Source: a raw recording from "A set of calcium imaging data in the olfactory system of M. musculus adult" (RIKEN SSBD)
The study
In vivo two-photon GCaMP imaging of the adult mouse olfactory system (sensory neuron cell bodies, their axon terminals in glomeruli, and mitral/tufted cells), comparing activity during nasal airflow and during odors at several dilutions.

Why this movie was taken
It is one of many recordings, in a series with guaiacol or acetophenone under periodic or continuous airflow; it was not chosen for what it shows. Here: guaiacol 1:1000, periodic airflow, one artificial sniff per 0.6 s, probably mitral/tufted cell dendrites in glomeruli (all inferred from labels or signals). GCaMP variant not recorded. Both panels show the same 509 x 24 µm strip, 0.66 µm per pixel. Top: fluorescence in gray, fixed contrast, lightly smoothed. Bottom: dF/F against the mean of 47-52 s, 4 µm blur: black no change, red +30%, yellow +80%, white +150% or more, blue -25%, cyan -50%. 207 frames, 0.106 s apart, each the mean of 3 scans, cover 47.0-68.8 s of a 76 s recording. Odor onset is not recorded; about 54 s is inferred from other trials. No motion or bleaching correction; detector offset not subtracted, and no breathing trace. No structure is labelled.

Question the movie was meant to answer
Does fluorescence along the strip change with the sniff cycle or with the odor, and if so where, when and in which direction?

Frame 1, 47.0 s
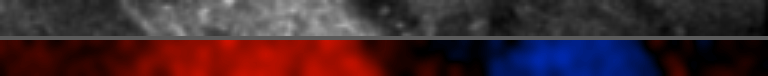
This strip crosses the glomerular layer of the mouse olfactory bulb, where sensory neurons sharing one odorant receptor converge on a common glomerulus and excite the tufted apical dendrites of mitral and tufted cells. GCaMP, probably in those dendrites, brightens as spikes and synaptic input raise calcium. Local periglomerular and short-axon cells inhibit each glomerulus and its neighbours, so output can rise or fall. In other work, airflow alone drives some sensory neurons, at least partly through mechanosensitivity (PMC7378796), so glomeruli can follow sniffing without odor. Here artificial sniffs arrive every 0.6 s, and guaiacol should join them near 54 s, testing how odor input reshapes that rhythm.

Before the inferred odor onset, the bulb is already active and uneven. A bright, fibrous territory about 155 µm wide sits roughly 20% above its own 47-52 s mean. Mouse glomeruli typically measure under 100 µm (PMC12686850), so it is one large glomerulus or two adjoining ones. A dimmer territory about 85 µm wide, beyond a dark gap, lies about 13% below its mean. Tissue between and beside them stays near baseline. Opposite signs within one frame argue against a uniform brightness change. The two may be at different phases of the sniff cycle, or one may be inhibited or drifting slowly; one frame cannot decide.

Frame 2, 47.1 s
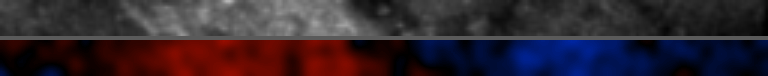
Calcium is falling in the bright glomerular territory, probably because its dendrites are past the peak of a sniff-driven burst. In about 0.1 s its signal drops from roughly 20% to 13% above its mean, unevenly, with one narrow zone near its middle falling closer to baseline. As spiking and synaptic input wane, pumps and buffers clear calcium and GCaMP dims. A loss this fast fits a 0.6 s cycle better than slow drift, but one step does not establish a rhythm.

The dimmer territory barely changes, from about 13% to 10% below its mean, so it has not yet clearly risen as the bright one falls. It may be near its trough, which would fit different sniff phases, though steady inhibition remains possible. The tissue on either side of it slips slightly below baseline, so part of the decline is shared along the strip, perhaps by weak widespread activity. Sideways tissue movement is unlikely to explain it, since structures hold position to within about 0.1 µm; a slight focus change is harder to exclude.

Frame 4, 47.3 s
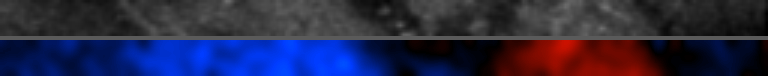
The two glomerular territories have swapped states within 0.2 s, so they probably follow the sniff at different phases. The large territory continues its decline from about 13% above its mean, through slightly below, to roughly 22% below as calcium clears from its dendrites. Meanwhile the smaller territory climbs from about 10% below to around 16% above, having already crossed its mean one step earlier. That rise rules out steady inhibition as the sole explanation for its earlier dimness. Because the mean includes the bursts, the large territory's low value need not mean inhibition; it may simply be a trough between sniffs.

Fibres and small bright spots hold their positions while the signs reverse territory by territory, which makes movement or focus change an unlikely main cause. Receptor-specific latency to airflow could produce the offset, as could local inhibition delaying one glomerulus; the frames cannot separate these. Tissue on the large territory's outer side also dims, more weakly, perhaps through shared input or out-of-focus light.

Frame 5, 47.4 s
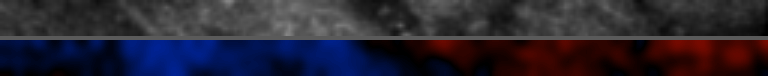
Calcium in the large glomerular territory has turned upward while the smaller one is already past its peak, so the two are still out of step. The large territory recovers from about 22% below its mean to roughly 9% below, slightly further along near its middle, and its fibres brighten again. Renewed sensory input is probably starting to depolarize its dendrites, though a single upward step does not yet show the next sniff burst. The smaller territory falls from about 16% to roughly 6% above its mean, so its burst was brief.

Tissue beyond the smaller territory rises from slightly below baseline to about 8% above, and a patch beside the dark gap also brightens slightly. These areas may belong to later-firing glomeruli or lateral dendrites. Both are dim, however, so small absolute changes look large. Structures stay in place to about 0.1 µm, and neighbouring territories change with opposite signs, so local activity is a better explanation than tissue movement.

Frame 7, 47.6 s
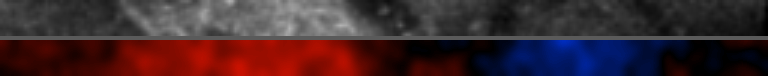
The large glomerular territory has entered another calcium burst about 0.6 s after the first high state, matching the artificial sniff interval. Its dendrites go from roughly 9% below their mean to about 14% above in one 0.1 s step, then climb more slowly to 20%. This supports the earlier guess of renewed sensory input: the steep rise probably reflects synchronous receptor-neuron firing that drives mitral and tufted spikes, and the slowing suggests that calcium entry is nearing balance with clearance. One repeat suggests sniff locking but does not prove it.

The smaller territory drops from about 6% above to 11% below its mean, returning to its starting state and so keeping its offset from the large one. Inhibition recruited by the large glomerulus could contribute, but a later airflow response would look the same. Tissue beyond the smaller territory fades to near baseline more gradually, so its brightening was also brief. The fibres stay in place, again favouring activity over movement.

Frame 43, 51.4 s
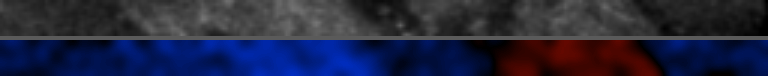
Both glomerular territories keep the same sniff-rate calcium rhythm about six cycles later, so the airflow drive and the circuit's response look stable before the inferred odor onset. The large territory still swings from about 22% below its mean to 15-20% above, rising steeply within about 0.1 s, holding briefly and then clearing. It is now in its falling phase, so its reversal since the last note is a difference in cycle position, not a loss of activity. The smaller territory again peaks while the large one is low, though its peaks, now about 10%, are slightly weaker than the first ones at 16%.

Tissue beyond the smaller territory again brightens between the two peaks, to 5-10%, supporting the earlier guess that it fires after the smaller glomerulus. Three repeatable phases fit receptor-specific latencies better than simple reciprocal inhibition, though inhibition may still sharpen the timing; in other work, tufted and mitral cells also prefer different sniff phases (PMC7378796). In a trial of the same strip under continuous airflow, this rhythm is absent before odor, so pulsed nasal airflow, not heartbeat or the animal's own breathing movement, drives it.

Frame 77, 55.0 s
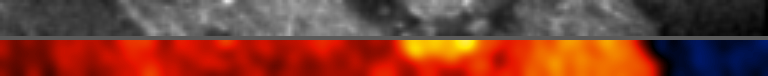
Guaiacol has probably reached the nose, because one sniff now drives far more calcium into several glomeruli than airflow alone did. After regular airflow bursts up to about 54.2 s, the large territory's trough is cut short at about 10% below its mean. It then rises to an ordinary 19% at 54.5 s, to roughly 92% within another 0.1 s, and to a peak near 114% before falling steeply to about 24%. Calcium therefore clears only partly. Stronger receptor-neuron firing probably recruits more dendritic spikes.

The odor burst also starts early: its half-rise comes about 0.08 s ahead of the airflow schedule. In other work, stronger odor input shortens mitral and tufted latency because receptor neurons reach threshold sooner (PMC6306510), and the same probably applies here.

The other areas follow in sequence. A rounded patch about 50 µm wide, previously near baseline, reaches roughly 85% one to two steps after the large territory's steep rise and clears more slowly; it is probably the edge of a third, odor-responsive glomerulus. The smaller territory dips only to about 5% below its mean, then climbs to about 50% at its usual late phase. Tissue beyond it stays slightly below its mean, up to about 9%, missing its usual late rise, so the response is selective; lateral inhibition is possible, but one cycle cannot show it.

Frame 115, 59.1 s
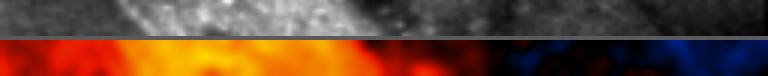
Guaiacol's effect has narrowed from a broad first-sniff response to sustained strong drive of mainly one glomerular territory. Over a full sniff, the large territory now swings from about 5% to about 100% above its mean, a little over twice its airflow-only swing. Its trough stays above the earlier 22% below, so calcium is probably not fully cleared between bursts. Bursts have repeated every 0.6 s, still about 0.07 s ahead of the airflow schedule, so the odor shifted their phase without changing their rate. Dimmer tissue on its outer side also pulses to about 33%, through its own input or out-of-focus light.

The smaller territory has lost its large first response but not all of its enhancement: it swings from about 9% below to 24% above, with peaks roughly twice their airflow size, still near the large one's trough. The rounded patch gave a weaker second response and faded within about three sniffs; it now stays within about 10% of its mean. Receptor-neuron adaptation or inhibition from local interneurons could each cut these responses; bleaching fits poorly with the large territory's sustained bursts. Tissue beyond the smaller territory missed its late rise for two sniffs and has since regained only about half of it, roughly 4%, so a partial, lasting suppression or masking of its airflow response is possible.

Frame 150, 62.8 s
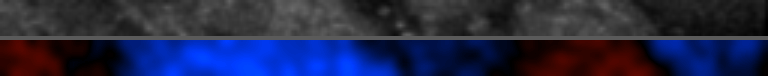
The large territory's odor-driven bursts have stopped abruptly, and it has gone from amplified to weaker than airflow alone. Its last amplified burst peaks near 97% at 60.1 s; within about 0.5 s calcium passes below the mean and sinks to roughly 35% below. One sniff then passes with no burst at all, the next ends about 23% below the mean, and later ones climb back step by step, so it now swings only from about 30% below to the mean itself, against 22% below to 20% above before odor. An end within one sniff fits odor removal better than gradual adaptation, and something now holds this glomerulus down. Desensitized receptor neurons would weaken the peaks. Lingering interneuron inhibition or dendritic after-hyperpolarization could also deepen the trough. The frames cannot separate these, although in other work most suppressive calcium responses in these dendrites came with reduced glutamate input (PMC8059884).

The suppression is local: the smaller territory fires on through the missed sniff, between about 13% below and 10-16% above its mean, and still peaks near the large one's trough. Weaker airflow or strip-wide bleaching therefore explains it poorly, though a local focus shift remains possible. The rounded patch stays slightly below its mean. Tissue on the large territory's outer side stays about 5-12% above its mean and has almost lost its sniff rhythm, so out-of-focus light from that territory cannot explain its elevation; its own input or slow calcium clearance is likelier.

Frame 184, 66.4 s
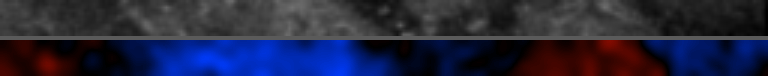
The large glomerular territory is recovering from its post-odor suppression, and its airflow-driven bursts are back to nearly their earlier swing. Its calcium now moves from about 29% below its mean to 11% above, whereas the peak only just reached the mean before. Peaks climbed from sniff to sniff until about 64.4 s and have since changed little. The rise is again steep, followed by a brief peak and clearance within about 0.3 s. Receptor neurons are probably regaining sensitivity to airflow, or local inhibition is waning.

The peak has recovered more than the trough, so the swing is almost normal but sits about 8% low. Residual inhibition or after-hyperpolarization could hold down calcium between sniffs. Strip-wide bleaching or focus drift is less likely, because the smaller territory has not dimmed.

The smaller territory, about 13% below to 13-17% above its mean, still peaks in the large one's trough, and tissue beyond it rises last, by about 7%. Guaiacol therefore left the firing order intact. Tissue on the large territory's outer side stays about 4-8% above its mean throughout the sniff, without the bursts it had before odor, which suggests slow calcium or local drift.

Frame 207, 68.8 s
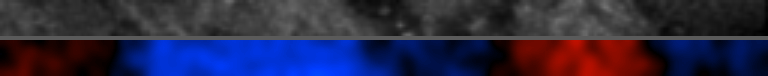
Airflow-driven activity has changed little since the last note, so recovery after guaiacol appears to have levelled off just below its starting point. The large glomerular territory still clears to about 27% below its mean, then rises within two to three 0.1 s steps to 11-15% above. Its peak therefore remains short of the 15-20% seen before odor. Slowly reversing receptor-neuron adaptation or lingering inhibition could account for this. Local focus drift could too, since the shortfall is small and steady, but strip-wide bleaching would also have dimmed the smaller territory.

The smaller territory, from about 13% below to 17% above, again peaks as the large one empties, and tissue beyond it follows with a brief rise of about 8%. The firing order thus outlasts the odor response. Tissue on the large territory's outer side stays roughly 4-8% raised without a clear burst. Over the movie, sniffing set when each territory fired, while guaiacol probably changed how strongly, and made the large one fire slightly earlier: broadly at first, then mainly in the large territory, followed by its transient suppression. A second guaiacol trial of the same strip shows the same sequence, which makes chance unlikely, though the odor timing itself is still inferred.

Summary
In the olfactory bulb, receptor neurons excite mitral and tufted dendrites within glomeruli while local interneurons restrain them. Before odor (47.0-54.4 s), airflow alone drove calcium bursts every 0.6 s: a large glomerular territory swung from about 22% below its mean to 15-20% above, a smaller one peaked in its trough, and tissue beyond rose last. In a trial of the same strip under continuous airflow this rhythm is absent before odor. From about 54.5 s, probably when guaiacol arrived, the large territory gave ten amplified bursts, the first peaking near 114%, each rising 0.06-0.08 s earlier in the sniff than airflow bursts. In the first sniff the smaller territory (about 50%) and a rounded patch (about 85%) joined in; the patch faded within about three sniffs, while the smaller territory stayed modestly enhanced. By 59.1 s only the large territory remained strongly driven, from near its mean to about 100% above. The response ended within one sniff after the last peak at 60.1 s, which fits odor removal better than gradual adaptation. Calcium then sank to about 35% below the mean and one sniff passed without a burst. By 62.6 s bursts again reached the mean; from 64.4 s their peaks levelled off at 8-15%, slightly below the starting size.

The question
The movie answers the question largely. Sniff-linked change is clear: the large territory is high at 47.0 s and low at 47.3 s and in each later trough, while the smaller one does the reverse about half a cycle later. The probable odor effect is clear in size and place: a rise in the large territory from about 54.5 to 60.4 s, a large first-sniff response in the smaller territory and patch, a reduced late rise in the tissue beyond, then a decrease confined mainly to the large territory. A second guaiacol trial shows the same sequence, and tissue moved sideways by well under 1 µm, so neither chance nor sideways movement is a likely cause. Without recorded odor timing or a breathing trace, the cause and absolute sniff phase remain inferred. The unsubtracted detector offset also makes percentages approximate, especially in dim tissue.

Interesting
1. Firing order survived the odor, but the odor advanced the large territory by 0.06-0.08 s while the smaller one barely shifted, so their separation widened. Receptor neurons may reach threshold sooner when odor adds to airflow; stronger odor input shortens mitral and tufted latency in other work (PMC6306510). Timing may come from receptor-specific latency more than from mutual inhibition. The order and the advance are fairly certain, their cause is not. Varying odor dilution and airflow strength, or blocking GABA receptors locally, would test this.

2. The large territory fell below its airflow-only range right after the response ended, then recovered over about four seconds. Acetophenone under continuous airflow was also followed by a fall of almost 30% below the pre-odor level, so pulsed airflow is not needed for it. Receptor desensitization, lingering inhibition or dendritic after-hyperpolarization could explain it; in other work, suppressed calcium in these dendrites nearly always came with reduced glutamate input (PMC8059884). The drop is clear, its mechanism open. Imaging receptor axon terminals alongside the dendrites, with and without GABA blockers, would separate input from output effects.

3. The response narrowed across sniffs: the patch fell from about 85% to under 10%, while the large territory's peaks slipped only from about 114% to 97% and its troughs from about 24% to 1-12%. Receptor adaptation specific to each glomerulus, or growing feedback inhibition that silences weaker glomeruli, could do this. The narrowing repeats in a second trial; the mechanism is a guess. Trials at several dilutions, with interneurons silenced, would test it.

